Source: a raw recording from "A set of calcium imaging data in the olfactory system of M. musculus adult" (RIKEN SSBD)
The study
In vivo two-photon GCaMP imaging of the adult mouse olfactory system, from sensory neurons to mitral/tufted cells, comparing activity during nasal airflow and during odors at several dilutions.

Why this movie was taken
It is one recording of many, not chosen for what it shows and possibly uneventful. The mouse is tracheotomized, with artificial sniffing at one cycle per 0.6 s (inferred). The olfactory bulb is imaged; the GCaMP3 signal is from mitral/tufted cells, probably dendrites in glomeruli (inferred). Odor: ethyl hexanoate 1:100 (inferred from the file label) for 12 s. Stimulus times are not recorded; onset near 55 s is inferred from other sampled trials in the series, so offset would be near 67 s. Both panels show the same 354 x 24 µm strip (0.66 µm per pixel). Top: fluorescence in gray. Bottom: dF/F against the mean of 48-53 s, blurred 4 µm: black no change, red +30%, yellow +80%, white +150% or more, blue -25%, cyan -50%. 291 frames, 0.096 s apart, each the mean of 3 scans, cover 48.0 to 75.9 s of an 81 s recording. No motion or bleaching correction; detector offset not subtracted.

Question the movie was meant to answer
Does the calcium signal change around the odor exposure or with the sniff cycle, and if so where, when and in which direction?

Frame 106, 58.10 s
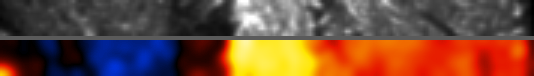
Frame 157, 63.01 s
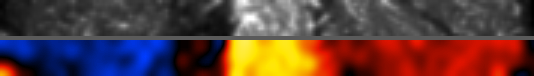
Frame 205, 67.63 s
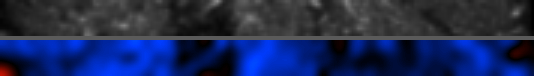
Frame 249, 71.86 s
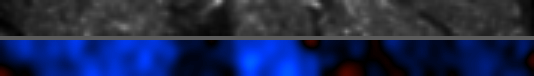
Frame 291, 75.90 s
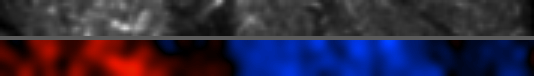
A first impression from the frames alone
The suppressed left patch pulses again late in the odor, then drops further when the odor stops. Seen: at 64.74 s parts of the patch touch or pass baseline, and swings of 10-14% are recorded up to about 66.5 s. At offset these pulses stop and the patch deepens to about 12-19% low. Release from odor-driven lateral inhibition would predict a rise. Inference: some odor drive had returned to this glomerulus while its mean was low, as if sensory input were recovering from block as the epithelium adapted.

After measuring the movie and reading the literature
Silenced smell unit pulses again, then goes dark
In four of four repeat recordings from one imaged spot, a patch of a mouse's smell-processing brain region responds strongly to an odor for about two seconds, falls below its resting brightness, regains growing sniff-by-sniff pulses while the odor is still on, and loses them for about five seconds when the odor stops; why is untested.

What is untested comes first: nothing here measures sensory input, odor concentration or inhibition, so the cause remains inference. What is seen is one patch, probably one glomerulus's mitral/tufted dendrites (inferred), in four of four trials of one field.

The patch is strongly excited for about 2 s (peak near +165%) and then sinks below its pre-odor level while the odor continues. From about 62 s a small sniff-locked ripple grows cycle after cycle, from 3.5-5.3% to 12-16% across trials, well above off-frequency noise. The last pulse carries the patch mean past baseline in two of four trials. At offset the pulses stop, and the patch rests on a flat floor near -28% with no detectable sniff ripple until about 72 s, then ends 14-34% above baseline. Trials correlate at 0.95-0.96, and where the odor comes 0.5 s later the pulses do too.

Light from the neighbour does not explain it: the middle patch pulses at constant size, the left leads it by about 55-75 ms, and 7-11 points remain after removing the largest leak allowed. In-plane motion is far too small. Axial motion cannot be measured, and pulses are somewhat larger on the outer side, but every third of the patch grows.

The 'further drop' needs rewording. Late troughs are about where unfinished calcium decay from each pulse would put them, so offset removes pulses and need add no inhibition. What stands out is that even the airflow ripple seen before odor (8-12%) is missing for about 5 s. The middle patch loses most of its ripple as well, though it keeps 5-6%. Loss of sensory drive fits both; release from odor-driven lateral inhibition alone predicts a rise.

The reader's idea, odor drive returning to a muted glomerulus, is therefore favoured (about 65%). Recovery from receptor-neuron block is plausible but unproven (about 40%). Neighbouring activity falls during the regrowth, so waning inhibition or a sagging odor supply could help.

The nearest opened paper, PMC8059884, reports adapting, facilitating, suppressed and biphasic glutamate input over successive inhalations. What is left as new is the full sequence within one exposure. The likely source paper could not be read and searches ran out, so it may be plotted there. Decisive tests: sensory-axon imaging of this glomerulus, a dilution series with an air control, and a longer odor with concentration monitored.

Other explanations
1. Waning lateral or feed-forward inhibition uncovers constant drive. For: from 59-61 s to 64.1-66.5 s the right mean falls from 44-54% to 14-26% and the middle from 74-94% to 60-73% as left pulses return. Against: the middle ripple is constant; at offset, when odor-driven inhibition should end, the left loses its pulses. Could cause the return but not the later silence unaided. About 18%.
2. After-effect inside mitral/tufted cells (potassium current, transmitter depression) following the onset burst. Against: responsiveness had returned by 66 s, yet the patch goes flat again at offset. About 12%.
3. Odor supply sags during 12 s. Not testable here; falling neighbour means fit it. It would be one way out of block rather than a separate mechanism.
4. Leak, focus or motion. In-plane motion is far too small; leak leaves 7-12 points after subtraction. Pulses are somewhat larger on the outer, corner side (late ripple by third 14.4, 11.4, 10.5% in trial 11), but every third rises in 4 of 4 trials. Axial motion cannot be measured from one plane; the absence of ripple after offset with sniffing presumably continuing argues against it. Under 5%.
5. A few dendrites only. Partly true: one filament near x 120 is brightest, but 99-100% of left pixels show a positive late pulse.

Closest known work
Nearest opened: PMC8059884 (passages). Same: glutamate onto mitral/tufted dendrites over successive inhalations can adapt, facilitate, be suppressed or be biphasic (26/748 glomerulus-odor pairs biphasic); sensitive glomeruli adapt more at high concentration; suppression usually comes with less glutamate. Left as new: collapse, regrowth of sniff-locked pulses within one 12 s exposure, and a flat floor after offset, in one patch; not in the passages read.
PMC6045664 (passages): sodium-channel inactivation proposed to limit receptor-neuron firing at strong odor; axon terminals, no late return in passages read.
PMC4585128 (passages): 30 s odor habituates glomeruli, attributed to the periphery; tests later pulses.
PMC5951802 (passages): responses decline on average until offset in long odors.
PMC8474650 (passages): bulb contributes to adaptation.
PMC11908152 (passages): non-monotonic concentration responses, modelled with inhibition.
PMC3761593 could not be opened.

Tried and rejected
Rejected as the main cause: middle-patch leak, gap leak, in-plane motion, saturation, black clipping, off-frequency noise. The color panel agrees: its red-minus-blue ripple in the left patch rises early to late and falls to 2-8 units after offset in 4 of 4, though it comes from the same recording and its color scale is nonlinear.
Processing: each frame averages 3 scans (0.096 s), leaving about 6 frames per sniff; this blunts pulses equally throughout and cannot create a three- to fourfold growth. Fixed contrast and gamma affect absolute percentages, not the order of events. The excerpt ends at 75.9 s, so the rebound's end is unseen.
Against my reading: middle patch keeps 5-6% ripple after offset; neighbour means fall during regrowth; outer third pulses most; patch mean crosses baseline in only 2 of 4; decay model slightly overpredicts troughs.
Not needed: a new inhibition at offset. Phase before odor and after offset is too noisy to use. A check stopped on an argument error and was rerun as a check. Two last searches were refused, so receptor-axon literature on long strong odors is unchecked.

